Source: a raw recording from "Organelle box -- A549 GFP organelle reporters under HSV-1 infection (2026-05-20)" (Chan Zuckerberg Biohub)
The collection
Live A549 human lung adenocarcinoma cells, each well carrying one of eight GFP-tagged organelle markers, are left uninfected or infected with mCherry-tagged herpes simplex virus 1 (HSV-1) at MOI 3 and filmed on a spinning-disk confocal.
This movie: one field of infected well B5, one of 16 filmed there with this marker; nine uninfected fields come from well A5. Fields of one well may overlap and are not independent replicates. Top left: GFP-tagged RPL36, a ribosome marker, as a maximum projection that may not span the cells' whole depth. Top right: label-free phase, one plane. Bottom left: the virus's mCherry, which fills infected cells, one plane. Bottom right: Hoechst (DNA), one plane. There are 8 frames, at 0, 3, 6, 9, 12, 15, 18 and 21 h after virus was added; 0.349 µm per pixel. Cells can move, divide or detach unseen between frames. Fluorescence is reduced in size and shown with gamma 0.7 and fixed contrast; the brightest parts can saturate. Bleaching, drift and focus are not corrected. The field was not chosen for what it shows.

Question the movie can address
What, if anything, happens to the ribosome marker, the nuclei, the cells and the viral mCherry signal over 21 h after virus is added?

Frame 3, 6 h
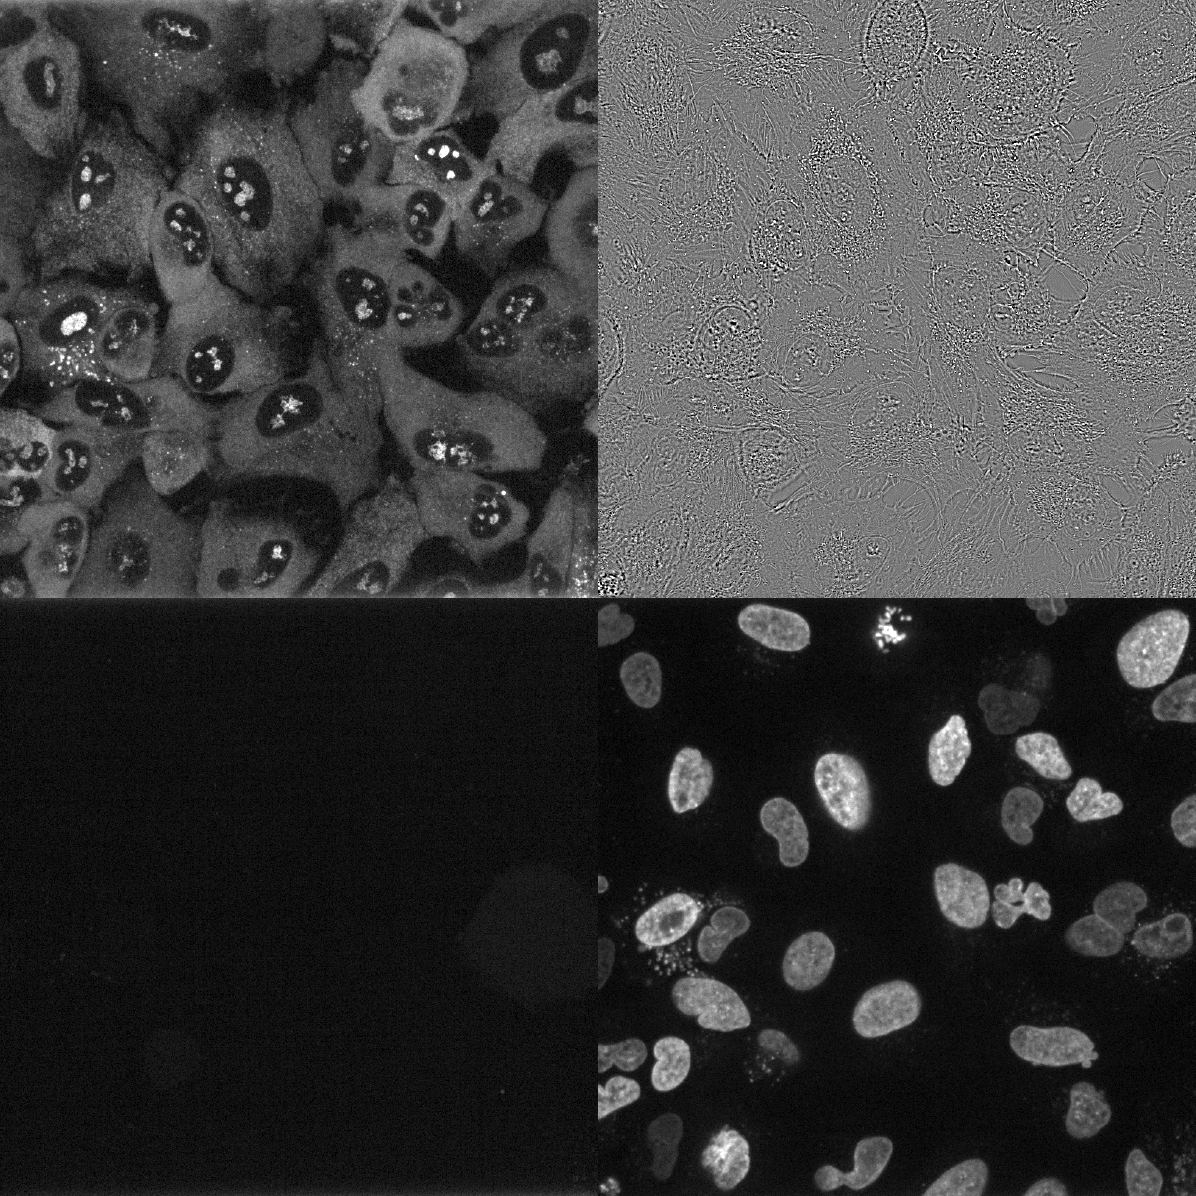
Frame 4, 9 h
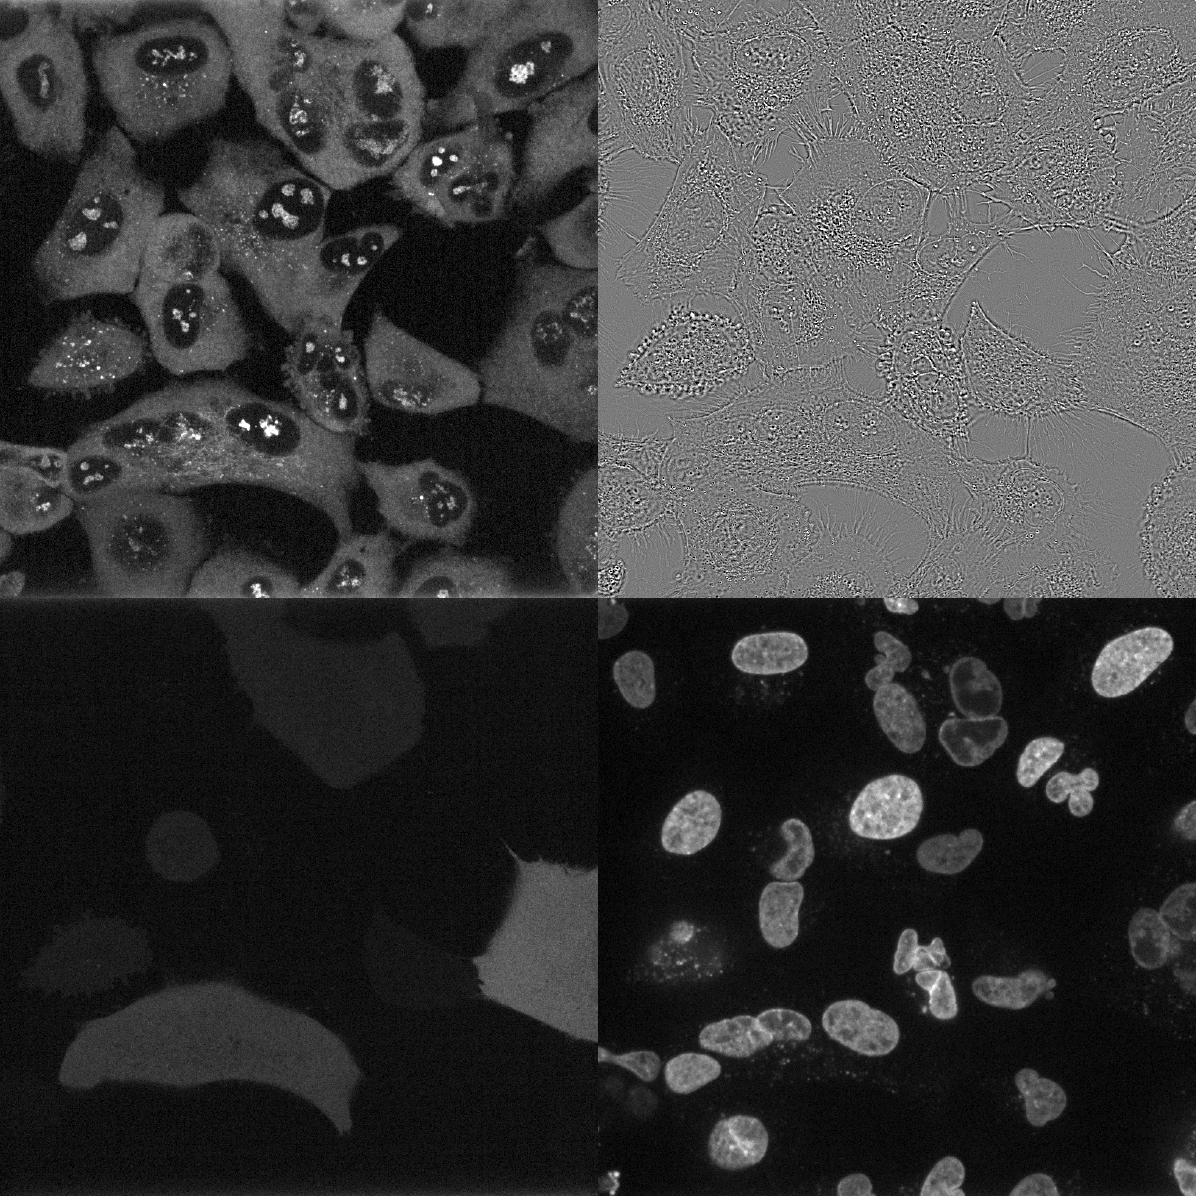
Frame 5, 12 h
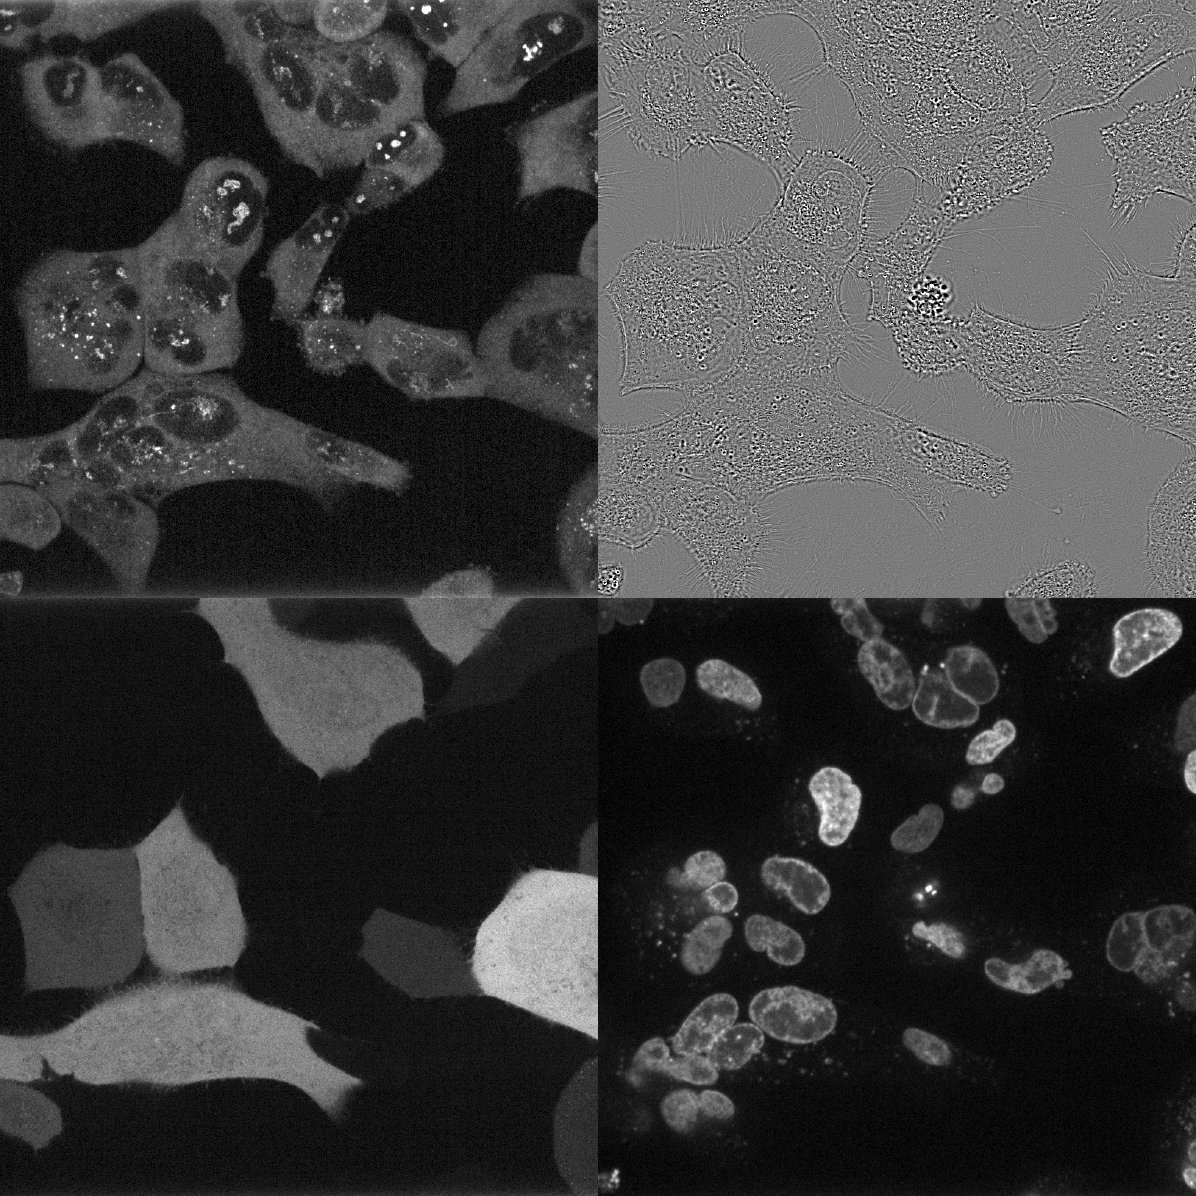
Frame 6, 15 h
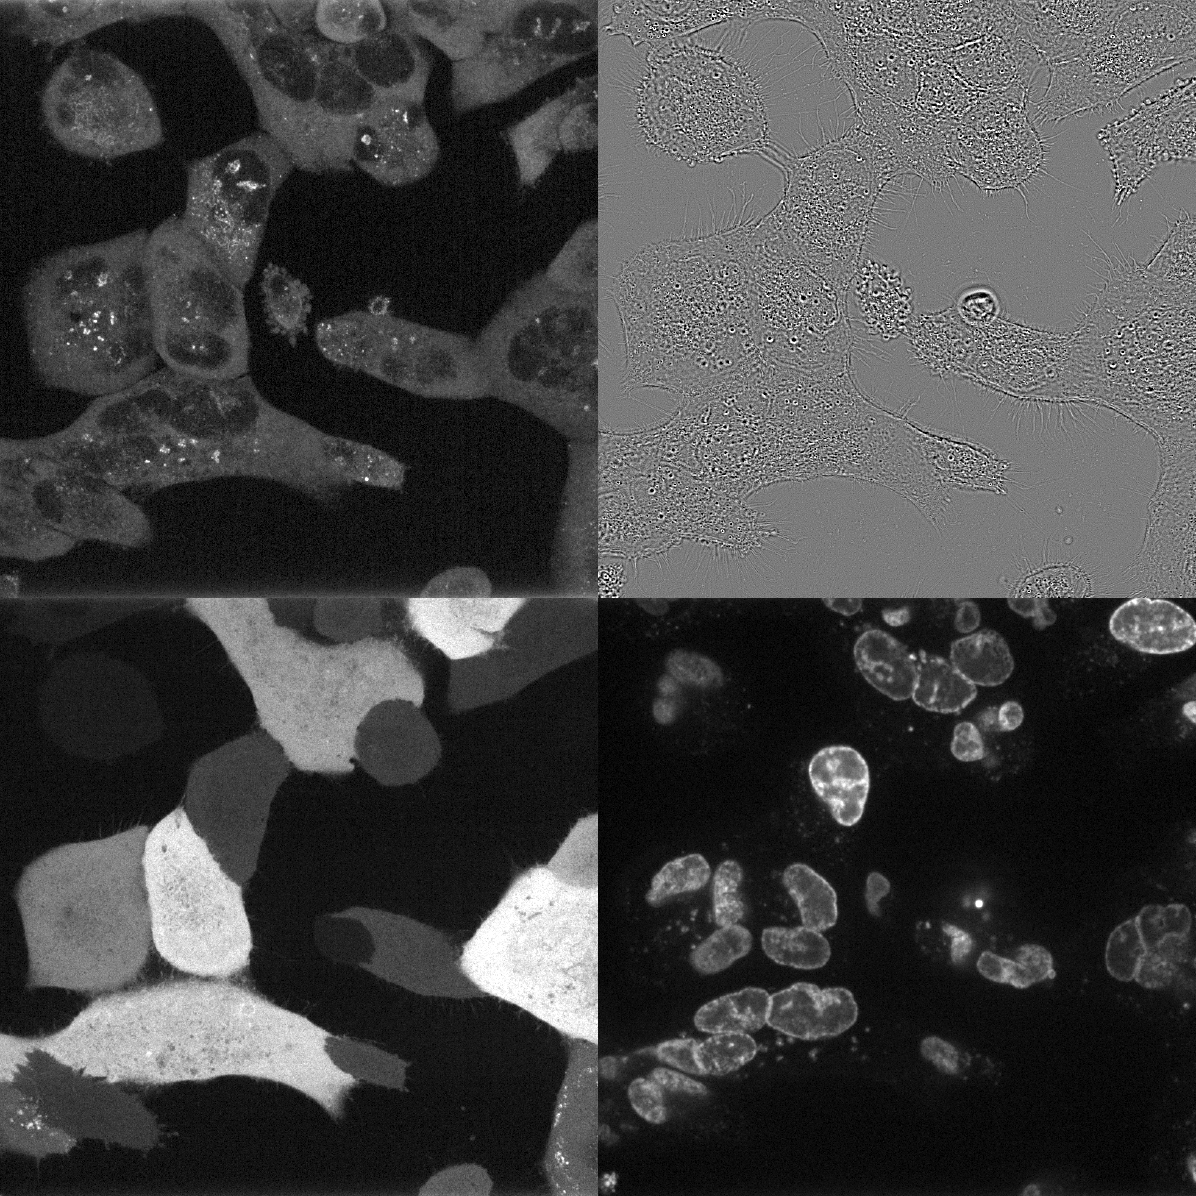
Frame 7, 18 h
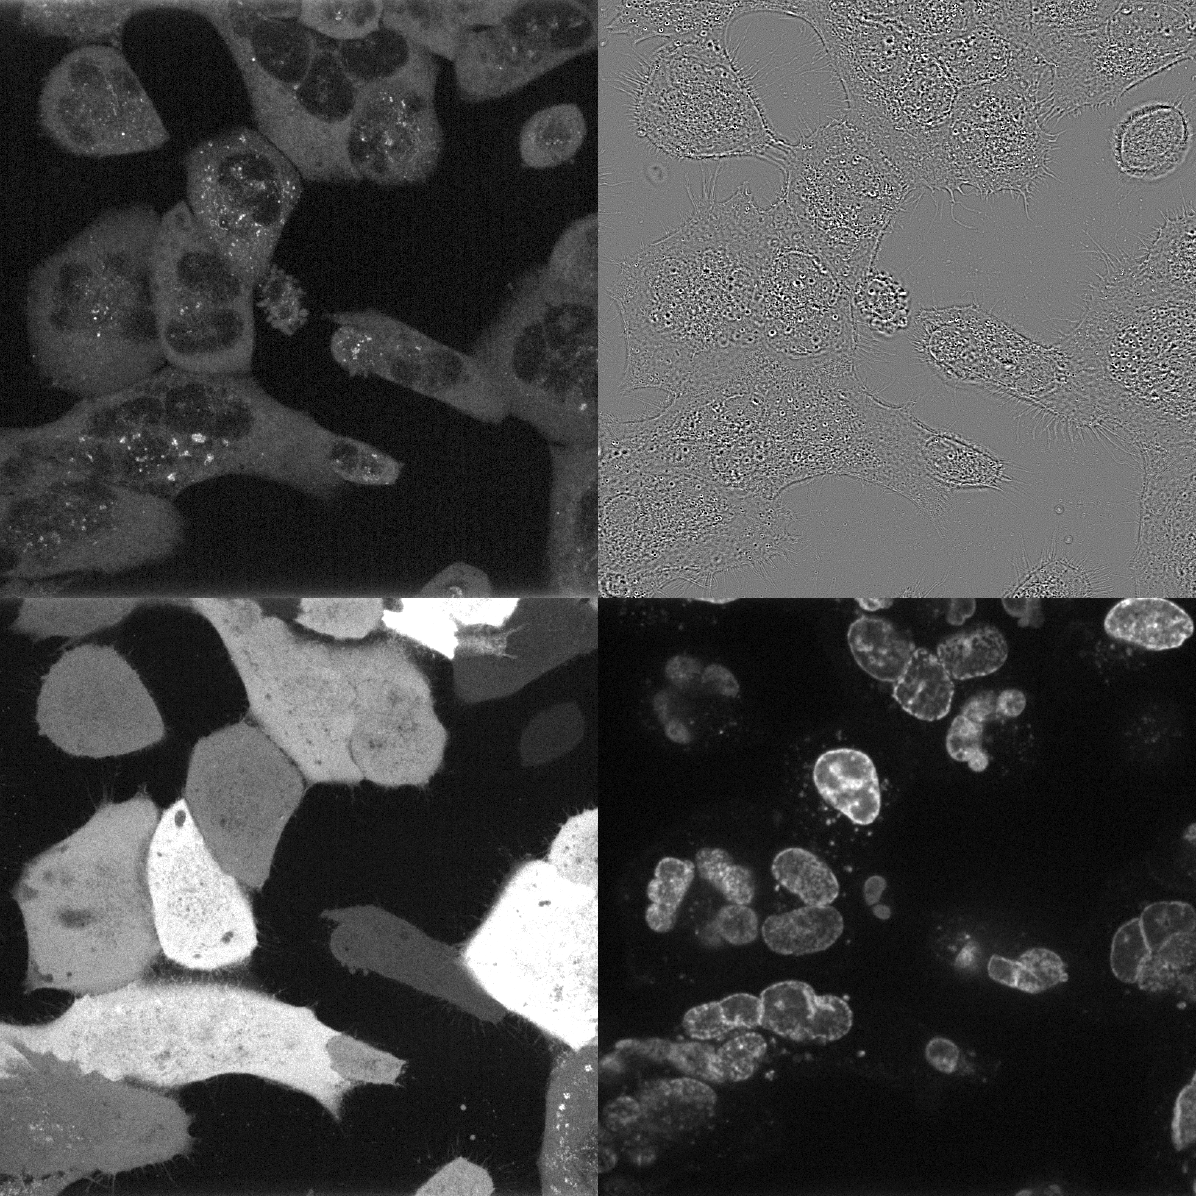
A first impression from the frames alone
Fusion-like events may be confined to an early window; later contacts between positive cells keep sharp borders. Seen: at 6 h only a small faint round mCherry patch lies in the region that at 9 h is a long evenly filled cell with several nuclei. At 9 h a small round positive cell lies where an evenly filled binucleate cell appears at 12 h. From 15 h many cells of different brightness touch for hours with sharp intensity steps. Established: HSV-1 glycoproteins can fuse cells, and glycoprotein D can occupy or down-regulate entry receptors on infected cells. Inference: an infected cell may fuse with a neighbour that still has receptor, while two cells that both express viral glycoproteins become mutually refractory. Syncytium size would then be set by how out of step neighbours are. Late-starting neighbours were mCherry-negative at 12 h but may already have expressed early glycoproteins.

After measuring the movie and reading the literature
Herpes-infected cells keep fusing after 12 hours
In herpes-infected lung cells, 3 of 6 measured cell mergers happened after 12 h (the latest at 18-21 h) and 2 of the 6 joined cells that both already showed viral mCherry, so merging is not confined to an early window, although a weaker slowing with infection stage was not tested.

Tests the claim would need but lacks: dense imaging with every contact scored, staining of gD and nectin-1, fusion blockade, and further wells. None can be done with these movies, so cause and mechanism are untested. What can be tested is whether fusion stops early and whether two mCherry-positive cells can fuse.

The reader's early fusions are real. At 6 h a faint round cell (29; background 19-21) sits among unlabelled neighbours; at 9 h there is one even cell with four nuclei (108-117). Two more pairs merge at 9-12 h. Sharp late borders are real too: one pair keeps a 1.6-2.4-fold step from 12 to 21 h.

The proposed window does not hold. Of six fusions measured, in two of four infected fields, three fall after 12 h, the last at 18-21 h in B5_8. Two of the six joined cells that were both above background: 201 and 112-143 before merging in main; 181 and a faint 40 in B5_8, against a local background of 19-23. Each pair had touched unfused while its partner was near background. After fusion the largest step across the former border is 0.08-0.13 of the mean in these two, against 0.45 and 1.18 before.

Several measurements limit this. Ten of twelve both-positive pairs were not scored as fused by 21 h. Against background-level partners, 3 of 13 fused in the first interval; since both-positive pairs were usually watched longer, a lower rate for them is quite possible. Eight persistent contacts had a background-level partner at first, but several are overlapping cells, and at 21 h three have steps of only 0.18-0.22, because brightness converges. A GFP border test failed to discriminate. A narrow pore could have fed the faint partner in B5_8 earlier than 18 h.

Could the data format produce the result? GFP is a maximum projection, so its borders can blur or overlap; the fusions are therefore judged on single-plane mCherry, where overlap can still create false borders. Fusion patches have no saturated pixels. Three-hour sampling cannot place the moment of fusion, and pairs were selected by eye.

The reading kept is narrow: in these fields fusion is not confined to before 12 h, and mCherry in both partners does not absolutely prevent it. HSV-1 cell fusion itself is established (PMC8472851); gD-dependent nectin-1 loss is reported in keratinocytes for entry (PMC10950026). The record has no paper. What remains new is only the descriptive timing in one well.

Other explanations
1. Absolute mutual refractoriness. For: 10 of 12 both-positive pairs scored as not fused by 21 h. Against: d, and more weakly f. Also 8 contacts with a background-level partner never visibly fused, though at MOI 3 an mCherry-negative partner may be infected. Under 5%.

2. Partial bias: fusion becomes less likely as the partner progresses. For: 3 of 13 in one interval against 2 of 12 over usually more than one. Against: d and f fused later rather than earlier in their contact. Not excluded; about 20%.

3. A slow or narrow fusion pore in d and f, so that the partner's low mCherry came from its neighbour. This would date fusion earlier and remove the 'both positive' status. Against: the partner in f is flat at about 40 with a sharp step. Not tested at 3 h; about 10-15%.

4. Overlap or pre-existing multinucleation. Several persisting borders, notably the two oval cells in B5_12, look like one cell lying on another, so they are weak evidence for refused fusion. For fusions a-d and f, separate tracked cells become one even compartment. Under 5% for those.

5. Convergent brightness mimicking fusion. Three unfused pairs reached step 0.18-0.22 at 21 h, close to fused values. d and f reached 0.08-0.13 with pooled nuclei. About 5-8%.

6. Saturation. 0% saturated pixels in fusion patches.

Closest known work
NEAREST OPENED: PMC8472851 (passages), review of HSV-1 virus-induced cell fusion, stating that virus spreads from infected to uninfected cells by fusion. Same: the phenomenon. Differs: no timing by partner stage in the passages read.

PMC10950026 (passages): in nTERT keratinocytes gD removes surface nectin-1 (reduced by 2 h, undetectable by 8 h) and superinfection is blocked by 6 h. Same: the mechanism the reader invokes. Differs: virus entry, not cell fusion, in the passages read.

PMC13556964 (passages): review; UL20 hypothesised to prevent fusion of infected cells with neighbours. Differs: no live contact data in the passages read.

PMC10675736 (listing only): US7/UL56 and syncytium formation.

LEFT AS NEW: only these descriptive timings in one well. I found no live HSV-1 study scoring fusion by both partners' stage, but the search covers titles and abstracts of openly licensed papers.

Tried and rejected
GFP minimum along the line as a border test: does not discriminate, because nuclei and seams both dip. An apparent B5_12 fusion at 18-21 h: rejected, 39/238 then 166/337-356 with a step. Nuclear-component counts as a fusion index: not used, touching nuclei merge. Rate per contact-hour by partner stage: not run; needs exhaustive blinded contact scoring and denser frames.

